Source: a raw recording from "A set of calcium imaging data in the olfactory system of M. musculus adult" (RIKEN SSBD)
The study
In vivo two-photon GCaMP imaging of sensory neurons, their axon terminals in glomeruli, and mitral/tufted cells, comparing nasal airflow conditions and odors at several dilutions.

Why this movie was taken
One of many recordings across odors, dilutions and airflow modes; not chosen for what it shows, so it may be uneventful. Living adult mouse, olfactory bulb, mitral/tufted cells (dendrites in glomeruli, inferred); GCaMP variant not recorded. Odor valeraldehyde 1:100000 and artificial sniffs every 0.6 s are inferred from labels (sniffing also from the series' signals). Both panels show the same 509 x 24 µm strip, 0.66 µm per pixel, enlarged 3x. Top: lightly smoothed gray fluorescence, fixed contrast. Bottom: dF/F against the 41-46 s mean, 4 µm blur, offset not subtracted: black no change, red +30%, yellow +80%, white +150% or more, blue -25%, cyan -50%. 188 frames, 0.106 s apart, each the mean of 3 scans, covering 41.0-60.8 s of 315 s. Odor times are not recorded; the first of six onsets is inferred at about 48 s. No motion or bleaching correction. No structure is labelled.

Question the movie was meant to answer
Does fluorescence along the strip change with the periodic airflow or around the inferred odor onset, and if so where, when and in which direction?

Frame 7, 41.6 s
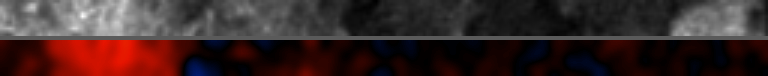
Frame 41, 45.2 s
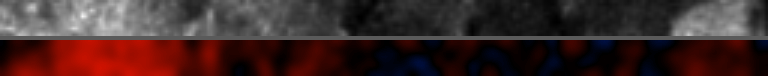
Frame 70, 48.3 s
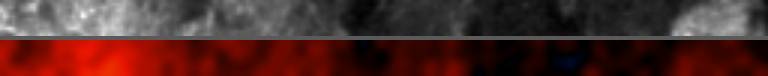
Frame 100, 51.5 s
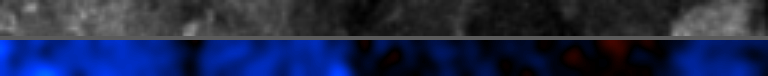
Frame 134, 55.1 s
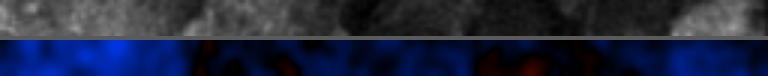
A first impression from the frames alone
The glomerulus with the strongest airflow rhythm loses its airflow peaks while its neighbours respond to odor, then returns at full or slightly larger size. Seen: the leader peaks at about +35% before the surge and at about +15% and +8% during it (48.8-49.5 s). It is back above +30%, with a hotter core, at 50.0 s and again at 51.2 s, while the neighbour is 20-30% below its mean. The loss lasts only as long as the neighbours' excitation. In-glomerulus adaptation would more likely outlast it. From the notes, the same domain rises under continuous airflow, so the sign may depend on airflow mode. Inference: fast lateral inhibition, weaker sensory release, or odor antagonising the mechanical response in the same receptors. A small real odor response may also be masked by lost rhythm, and scattered light from the bright neighbours would make the true drop larger than measured.

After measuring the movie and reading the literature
Odor briefly weakens one glomerulus's airflow rhythm
In one mouse recording, the olfactory-bulb spot that pulses most strongly with each puff of air lost about a third of its pulse during the two puffs when the spots around it responded to an odor, and was back at full strength on the next puff; why is not tested.

In this strip through the glomerular layer, one domain pulses with every puff of air more strongly and earlier than the others. The question was whether that rhythm shrinks while the rest of the strip responds to odor. It does, in 2 of 2 odor cycles and in none of the other 30: its gain falls to 0.64 and 0.67 of normal, while the lowest other cycle is 0.84. Core peaks drop from +28±6% to +13% and +8%, and the next is +41%. This holds in all 9 inner bins across the domain but not in the 3 bins at its margins, where neighbouring light mixes in. The rhythm is weakened by about a third, not abolished, in the signal as recorded.

The tests that would give the cause could not be run. The five later presentations, a flow trace, a blank-valve trial, sensory-axon imaging and receptor block are all missing. What follows about cause is inference.

The loss is not obviously made by the recording. Sampling a normal cycle at the same frame times never gives such small peaks. The strip does not shift sideways and the leader is not saturated. A small focus change in depth cannot be fully excluded, though troughs are not raised and recovery takes one cycle. Scattered light from neighbours adds signal, so it hides part of the drop, but my attempt to remove it gave inconsistent sizes.

Timing favours something fast. The strongly responding domains rise at 48.62 s, the leader falls below its template one frame later, and it is normal at 49.90 s. Inhibition within the bulb fits best, at about 40%. Reduced sensory input is nearly as credible: suppressed M/T glomeruli usually receive less glutamate, and receptor antagonism is common. A change of nasal flow when odor is added is also serious, because this most airflow-sensitive domain would show it most.

Some measurements went against the inhibitory reading or the airflow-mode reading. In the continuous-flow movie the domain rises with odor, but its second pulse barely exceeds background and the scatter level, and the dip between pulses is within noise. So a change of sign between airflow modes is not established.

The nearest paper I opened reports M/T glomeruli suppressed when others are excited (PMC11908152). The probable source, Iwata et al. 2017, was not readable; citing papers describe odor changing the phase of airflow rhythms, and it may already plot this trace. What is left is a cycle-resolved example of a known kind, from one presentation, one domain and one mouse.

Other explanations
1. Reduced sensory input (odor antagonising or occluding the mechanical response in the same receptors, or presynaptic GABA-B/D2 inhibition): about 28%. For: suppressed M/T signals usually come with reduced glutamate; receptor antagonism is common (PMC7335155). Against: odor clearance must finish within one cycle; the domain rises, not falls, with odor in continuous flow (+43% and +31%), but this is weak because the dark gap rises +28% from scatter alone and the largest non-odor value is +28%.
2. Odor delivery alters nasal flow or pressure for two cycles: about 22%. For: the most airflow-sensitive domain would show it most; exactly two cycles; no flow trace. Against, weakly: troughs and timing hardly change. Other domains cannot act as controls because they respond to odor.
3. Phase or timing change, or a small early odor response colliding with the airflow rise: about 7%. For: the leader is +3 SD high at 48.62 s; lags of -24 and +20 ms exceed the 6 ms pre-odor SD. Against: lags have opposite signs.
4. Axial focus, motion, scatter, saturation, sampling: about 3%.
Slow adaptation inside the domain: unlikely, since the next cycle is full or larger.

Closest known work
Nearest opened: PMC11908152. Same: M/T glomeruli suppressed, more so when excitation elsewhere is larger. Differs: awake mice, concentration series, no imposed airflow cycles. What is left as new is only the cycle-by-cycle view: an imposed airflow rhythm reduced by about a third for two cycles and full on the next.
- Iwata et al. 2017 (not open; known through PMC12506969, opened a check, and PMC7378796, opened). Same: airflow rhythm changed by odor. Differs: described as phase change; here amplitude. It may already show this trace.
- PMC8059884 (opened). Same: M/T suppression during odor. Differs: favours reduced glutamate drive.
- PMC7335155 (opened). Same: receptor-level suppression. Differs: odor mixtures, not odor against airflow.
- PMC3027679 (opened). Same: imposed nasal airflow patterns M/T firing, with suppressive patterns. Differs: rat single units.
- PMC13116878 (opened). Same: partly airflow-driven basal activity allows odor-evoked decreases. Differs: slow basal imaging.
- PMC7378796. Same: inhibitory odor responses on a sniff-locked baseline. Differs: whole-cell recording.
- Economo et al. 2016 (PMC6474342) and Wachowiak et al. 2013 (PMC3690468): tried, not open.

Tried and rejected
- Texture-based scatter removal: suggested near-complete loss (peaks about -7%), but gave -28 to +24% across sub-regions and filters, with the higher values within about 2 SD of pre-odor peaks, and it under-reads known odor domains. Not used as a size.
- Inhibitory undershoot in the continuous movie: within one baseline SD. Withdrawn as evidence.
- Lasting post-odor increase: p=0.19.
- Sampling or three-scan averaging as cause: template test, rejected.
- In-plane motion and saturation: rejected.
- Continuous movie as negative control: not usable.
- One script failed on syntax and was rerun.

